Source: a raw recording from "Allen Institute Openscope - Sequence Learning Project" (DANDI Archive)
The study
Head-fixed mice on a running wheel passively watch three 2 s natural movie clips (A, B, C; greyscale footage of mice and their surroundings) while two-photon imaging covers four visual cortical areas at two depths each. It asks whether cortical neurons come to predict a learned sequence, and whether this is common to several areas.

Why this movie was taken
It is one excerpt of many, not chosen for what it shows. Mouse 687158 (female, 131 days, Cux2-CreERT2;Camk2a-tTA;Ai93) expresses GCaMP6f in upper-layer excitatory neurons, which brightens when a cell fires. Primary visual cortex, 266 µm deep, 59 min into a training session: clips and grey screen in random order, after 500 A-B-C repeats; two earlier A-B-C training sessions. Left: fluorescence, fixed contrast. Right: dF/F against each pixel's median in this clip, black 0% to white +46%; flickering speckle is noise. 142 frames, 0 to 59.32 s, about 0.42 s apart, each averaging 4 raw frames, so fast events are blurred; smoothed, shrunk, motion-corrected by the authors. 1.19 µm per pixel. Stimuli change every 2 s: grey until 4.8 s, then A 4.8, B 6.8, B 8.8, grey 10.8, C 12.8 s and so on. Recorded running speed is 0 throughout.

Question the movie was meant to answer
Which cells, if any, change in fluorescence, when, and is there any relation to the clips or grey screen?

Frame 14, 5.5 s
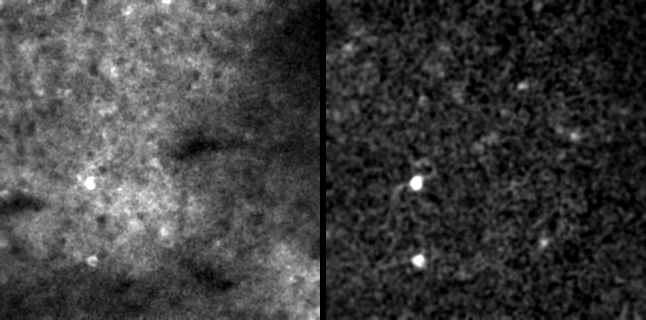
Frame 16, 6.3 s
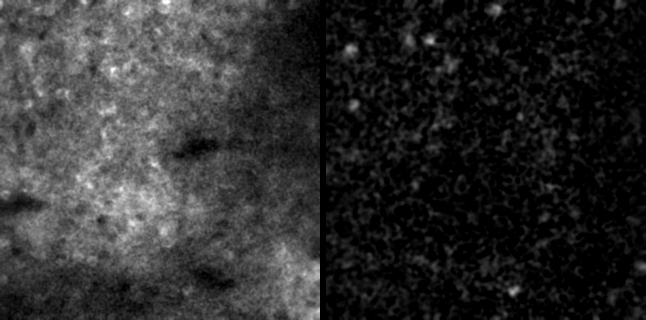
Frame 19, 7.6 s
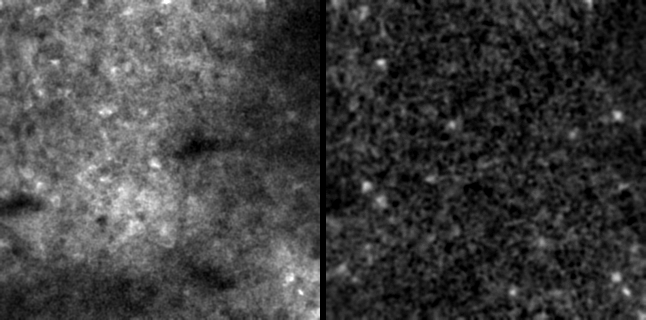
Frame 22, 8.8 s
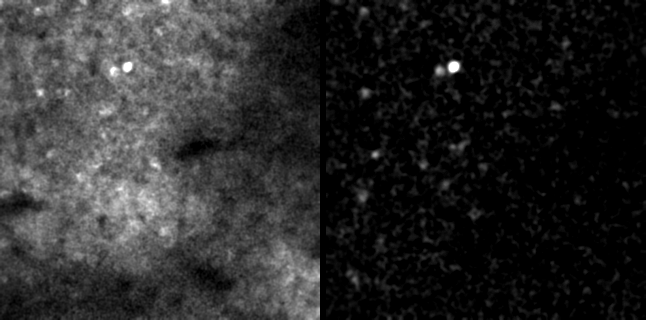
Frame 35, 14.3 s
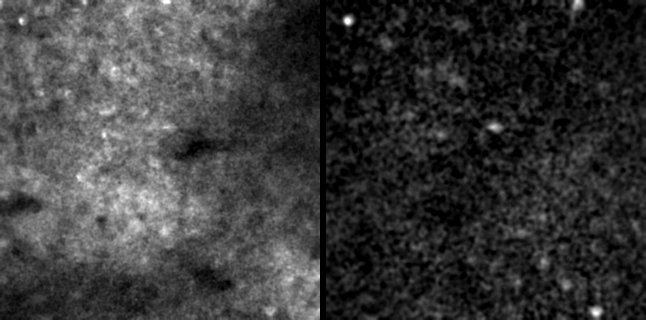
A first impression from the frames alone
One neuron is active in every grey-screen period and in essentially no clip. Seen: the same spot rises at about 1.3, 12.2, 26.5, 33.7, 46.7 and 53.9 s, once in each of the six grey periods, and is still or again raised at 55.1-55.5 s. During clips it shows only decay just after grey. Its position is stable, so it is one source. This is the most consistent stimulus relation in the excerpt. Where grey onset is visible, the delay is about 0.9-1.9 s, too late and too variable for a simple offset response. Inference: it may be suppressed by contrast and released under grey, prefer uniform luminance, follow a pupil change under grey, or respond when an expected clip does not appear.

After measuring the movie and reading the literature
A visual cortex neuron that prefers blank screen
In this one-minute excerpt one neuron in mouse primary visual cortex brightened in all six blank-screen periods and started no clear event during the movie clips, which resembles known cells that are quiet while a picture is shown and active when it is gone, although the cause was not tested.

What could not be tested comes first: pupil and eye position, the brightness of the clips, grey after clip C, and the rest of the session. The cause is therefore open. Two measurements in other sessions went against a strict grey-only cell.

While the mouse sat still, one layer 2/3 cell in primary visual cortex behaved opposite to its surroundings. Neighbouring tissue dimmed by 2-5% under grey compared with clips; this cell rose by 22-42% at its peaks in raw fluorescence. It did so in 6 of 6 grey periods, and 0 of 68 clip frames away from grey exceeded z 2.5. Motion was at most 0.2 px and no pixel saturated. It is the most grey-related of 236 sites, beyond anything in 3,000 random stimulus orders at any site. Averaging four frames blurs its timing but could not produce this.

The first reader's details need amending. Grey bouts hold up to three rises. First rises come at 0.4-0.9 s in four of five bouts and 1.5 s in one, so an offset response is not excluded. Activity falls back within two of three longer grey runs, so purely sustained release from contrast fits less well.

The likeliest reading is a stimulus-off neuron. The nearest paper I opened, PMC12094227, describes visual cortical cells, pyramidal ones included, suppressed by all images and active in their absence. In layer 2/3, PMC10849505 found grey-active cells before and after sequence training. What is left as new is one more example, with natural clips.

An expectation signal is less likely: 0 of 7 transitions that broke the learned order gave an event, while 5 of 5 entries to grey did. Omission by blank alone is not separated from this.

Four days earlier, at the position given by registration, the grey relation is present but weak: one clear and two marginal events in 6 grey bouts, none in 77 clip frames away from grey, p 0.003 at that site and 0.05 across the field. In the fixed-order session, which has no grey, the matched position rises during an A and a C clip. The preference may be partial or change over days, or the match may be imperfect.

Other grey-related cells exceed the whole-field null in the AM movie (5 of 125) but not the PM movie (0 of 227). The claim is limited to this cell and excerpt: real, clear, and of a known kind.

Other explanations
1. Luminance preference: about 13%. For: grey may differ from the clips in mean luminance. Against: decay within two grey runs. Not testable here: clip luminance is not available.
2. Expectation or omission signal: about 6%. For: all five greys with a known predecessor replaced an expected clip. Against: 0 of 7 unexpected clip-to-clip transitions gave an event (max z 1.1, where 5 of 5 entries to grey gave 6.1-8.9 on the same clip-based baseline), and it re-activates at 55.1 s, in the second of two greys. Omission by blank, as distinct from a wrong clip, is not separated; no grey followed C in view.
3. Pupil, eye movement or arousal change under grey: about 12%. Not testable here: no pupil or eye data; running is 0 throughout.
4. Chance among many sparse cells: about 3%. Exceeds the whole-field null, but one minute only.
5. Motion, focus, neuropil or display: under 1%.

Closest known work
Nearest: PMC12094227 (opened). STIM-OFF clusters in visual cortex are suppressed during images and up-modulated in the interval and omissions, without image specificity, and include pyramidal cells. Same: off in pictures, on in their absence. Differs: spiking in an active task with 250 ms images; step or ramp rather than a rise that decays; commoner in deep layers and higher areas than V1. It cites an imaging study of superficial V1 excitatory cells with STIM-OFF cells, which I did not open.
PMC10849505 (opened): layer 2/3 V1, passive sequence training; counts grey-responsive cells, finds a group active about 300 ms after grey onset and ramping cells, present before training; 1 of 107 B-responsive cells fired exclusively at omission. Differs: gratings, 0.8 s grey.
PMC7591255 (opened): past surveys report 1-5% suppressed-by-contrast neurons; VIP cells are a major source in V1; layer 2/3 Cux2 cells as a population respond more at low contrast. Differs: gratings.
PMC12893793 (opened): V1 responses shift in both directions with mean luminance; scotopic against photopic, not brief grey.
PMC7043888, PMC11787536 (abstracts only): VIP and excitatory responses to omissions or familiarity.
Left as new: only one further example, under 2 s natural clips with interleaved grey.

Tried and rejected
Rejected as causes: neuropil subtraction (present in raw traces), motion, saturation, whole-field brightening (neighbours dim), selection from 236 sites (whole-field null), general mismatch (0 of 7 violations). Projection, averaging, excerpting: the 4-frame average blurs times by about 0.4 s and cannot create an event locked to grey; dF/F against the clip median could make decay or dimming look like silence, but unprocessed fluorescence rises too; excerpting cannot create the relation but may make it look absolute, as the other sessions suggest. A second site here (y 146, x 63) passes the whole-field test (p 0.0003) with z above 2.4 in 5 of 6 bouts, but raw fluorescence does not rise in one of these (44.8 s bout, -0.5%), so it is less secure; its match in the earlier session shows no grey relation. Running does not explain the AM cells (correlation with running -0.06 to 0.25; running with grey 0.07), but four of the eight top AM sites are close together with similar timing and may not be independent.

